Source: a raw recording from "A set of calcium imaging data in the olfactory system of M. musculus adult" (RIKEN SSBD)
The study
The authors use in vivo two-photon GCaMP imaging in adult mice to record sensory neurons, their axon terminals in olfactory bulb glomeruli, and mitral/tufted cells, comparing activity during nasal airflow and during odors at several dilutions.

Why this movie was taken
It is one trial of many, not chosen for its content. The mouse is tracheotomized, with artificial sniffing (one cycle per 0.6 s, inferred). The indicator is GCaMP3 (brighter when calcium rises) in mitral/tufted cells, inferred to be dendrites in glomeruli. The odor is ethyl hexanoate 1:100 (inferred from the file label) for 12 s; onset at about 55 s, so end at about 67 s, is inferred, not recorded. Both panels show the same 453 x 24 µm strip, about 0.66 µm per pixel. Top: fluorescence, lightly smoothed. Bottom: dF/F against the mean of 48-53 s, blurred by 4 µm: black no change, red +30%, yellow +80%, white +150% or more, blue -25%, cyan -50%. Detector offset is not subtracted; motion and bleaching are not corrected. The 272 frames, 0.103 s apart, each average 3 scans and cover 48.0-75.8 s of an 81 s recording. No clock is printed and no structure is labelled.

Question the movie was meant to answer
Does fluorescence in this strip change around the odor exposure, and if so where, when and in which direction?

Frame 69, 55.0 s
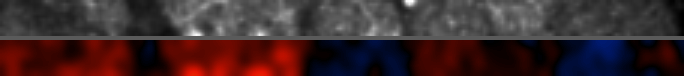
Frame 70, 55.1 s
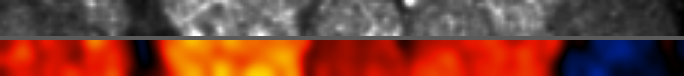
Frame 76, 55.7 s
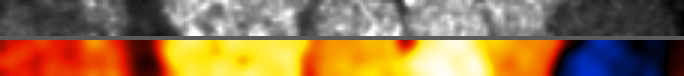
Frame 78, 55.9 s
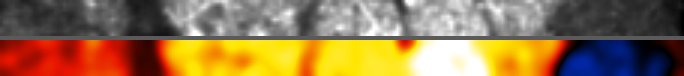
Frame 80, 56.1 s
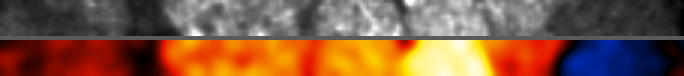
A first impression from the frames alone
A strongly excited glomerulus inverts to suppression during continuing odor while its neighbours keep responding. Frames: the large domain peaks near 94% above reference at 55.7 s, weakens by 58.0 s, crosses reference near 59 s and stays below it until about 70 s, with most of its sniff swing lost. The dim domain and first tuft keep pulsing on either side, so odor and airflow still arrive and a field-wide optical cause is unlikely. Ordinary adaptation would reduce a response; this goes below rest and removes airflow drive too. Candidate causes (inference): depolarization block of high-affinity sensory neurons, presynaptic inhibition of their terminals, or growing inhibition of mitral/tufted dendrites. The first four odor seconds and the rest of the exposure would give opposite signs for the same glomerulus.

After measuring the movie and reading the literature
Smell-excited brain unit falls silent mid-odor
In one mouse, in 4 of 4 recordings of the same spot, one odor-processing unit lights up strongly for about two seconds of a fruity smell, drops below its resting level while the smell is still on, and returns above rest about four seconds after the smell stops; a 2024 study already described this pattern for similar smells.

What decides the cause could not be tested: no blank, other dilution, sensory axon recording or blocker was available. What follows is one domain in one mouse, in 4 of 4 trials.

The mouse breathes through a tracheal tube while air is drawn through its nose every 0.6 s (inferred in the record). At rest the strip pulses weakly with that airflow. When ethyl hexanoate arrives at about 55 s, four domains brighten strongly, a dim one brightens and keeps pulsing, and one at the right is suppressed.

The large domain departs from its excited neighbours. It peaks at about twice resting fluorescence (+1.06, sniff-averaged) at 56.1 s, crosses rest at 59.4 s and stays 13-17% below it until the odor ends. The airflow-phased part of its rhythm is essentially zero late in the odor in all four trials. The dim domain (+0.59) and first tuft (+0.56) keep pulsing, so odor and airflow still arrive. Recovery comes at 71.1-71.8 s, not about 70 s, and overshoots to nearly +0.5 with about twice the original sniff swing.

Could processing have made this? Averaging three scans leaves about six samples per sniff, which cannot create a seconds-long inversion. Registration leaves it unchanged; offset and background subtraction deepen it. The excerpt omits the first 48 s and last 5 s, so longer baseline drift and the end of the overshoot are unseen. The depression is uneven: 36 of 36 sub-blocks average below rest, 3 by under one SD.

The best explanation, inferred, is that sensory input to this glomerulus fails. Depolarization block is one form, strong adaptation another; the gradual fall does not separate them. Going below rest is not special evidence for block: three neighbours also fall below rest and lose airflow modulation after the odor, in 4 of 4 trials. Inhibition is a live rival, since the right domain loses its rhythm with no prior excitation. That domain, however, recovers at 67.1-67.7 s, about four seconds before the large one, against fast inhibition from imaged neighbours.

This is essentially known. Conway and colleagues (PMC11633753) saw the most sensitive glomerulus fall below baseline during a strong ester and rebound later, with the rapid adaptation also in sensory terminals and unchanged by GABA-B and D2 blockers; they modelled it as depolarizing block. A glutamate study (PMC8059884) found that suppressed mitral/tufted signals nearly always accompany suppressed input. The likely source paper could not be read.

What may be new is small: the loss of airflow-phased modulation, and a doubled sniff rhythm on recovery. Its phase lead (29-36 degrees) depends on the assumed sniff frequency, so leftover odor is only a suggestion.

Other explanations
1) Lateral or feedforward inhibition of mitral/tufted dendrites, about 20%. For: the right-hand domain is suppressed from odor onset, with late/pre swing 0.22-0.31, so the same loss of rhythm occurs in this field without prior excitation. Against: it recovers at 67.1-67.7 s in 4 of 4, whereas the large domain stays down to 71.1-71.8 s in 4 of 4; fast inhibition tied to the imaged neighbours does not fit. Slow or within-glomerulus inhibition, and inhibition from unimaged glomeruli, are untested. 2) Presynaptic inhibition of sensory terminals, about 8%: untested here; in Conway the blockers left adaptation unchanged. 3) Transduction adaptation without block: inside the peripheral class and not excluded. The first reader's argument that adaptation cannot go below rest is weak, because rest includes airflow-linked drive: first tuft, middle and fourth domains also fall to -0.23 to -0.45 after odor in 4 of 4 trials, with swing cut to 0.08-0.41 of pre-odor. 4) Intrinsic after-hyperpolarization, about 5%: could explain post-odor dips, less easily loss during odor. 5) Motion, focus, bleaching or processing, under 2%: see artefact tests; axial motion was not measured directly, but neighbours diverge and the domain later exceeds baseline.

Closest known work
Nearest opened: PMC11633753 (Conway 2024, passages read). Same: mitral/tufted glomerular calcium; the glomerulus most sensitive to an ester (ethyl tiglate) responds, then falls below baseline during strong odor (adaptation index about 1.15) with a delayed rebound; a hexyl acetate glomerulus also drops below baseline; rapid adaptation also in sensory terminals, unchanged by GABA-B/D2 blockers; modelled as depolarizing block. Differs: other odors and delivery, a concentration series, and the passages read do not report loss of airflow-phased modulation. PMC8059884 (opened in part): glutamate onto mitral/tufted dendrites becomes strongly adapting at higher concentration in many glomeruli; biphasic responses in 3.5% (26/748) of glomerulus-odor pairs; suppressed mitral/tufted calcium nearly always accompanied by suppressed glutamate. PMC11908152 (opened in part): non-monotonic mitral/tufted glomeruli explained by inhibition, explicitly not rapid adaptation. PMC4585128 (abstract only): habituation after 30 s of odor attributed to reduced peripheral input. Lecoq 2009: cited in a check, not found by search.

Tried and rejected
Motion: registration changed values by under 0.02. Offset and shared background: deepen the suppression rather than cause it. Saturation, repeated frames: absent. Bleaching: rejected by the overshoot. Neighbour-driven fast inhibition: disfavoured, as the right domain recovers about 4 s earlier. Below-rest loss of airflow drive as unique to this domain: rejected, three neighbours show it after odor. Trial duplication: high-pass correlations of 0.23-0.71 include shared signal, so that test is inconclusive; traces differ in sniff phase and noise. Overshoot phase: lead 29-36 degrees registered, but a 0.002 Hz change in assumed sniff frequency moves it by about 17 degrees, range 13-53, and the frequency was itself fitted on neighbours assumed to keep their phase; sign holds in 4 of 4, size is uncertain. Dilution series and blank: not available.

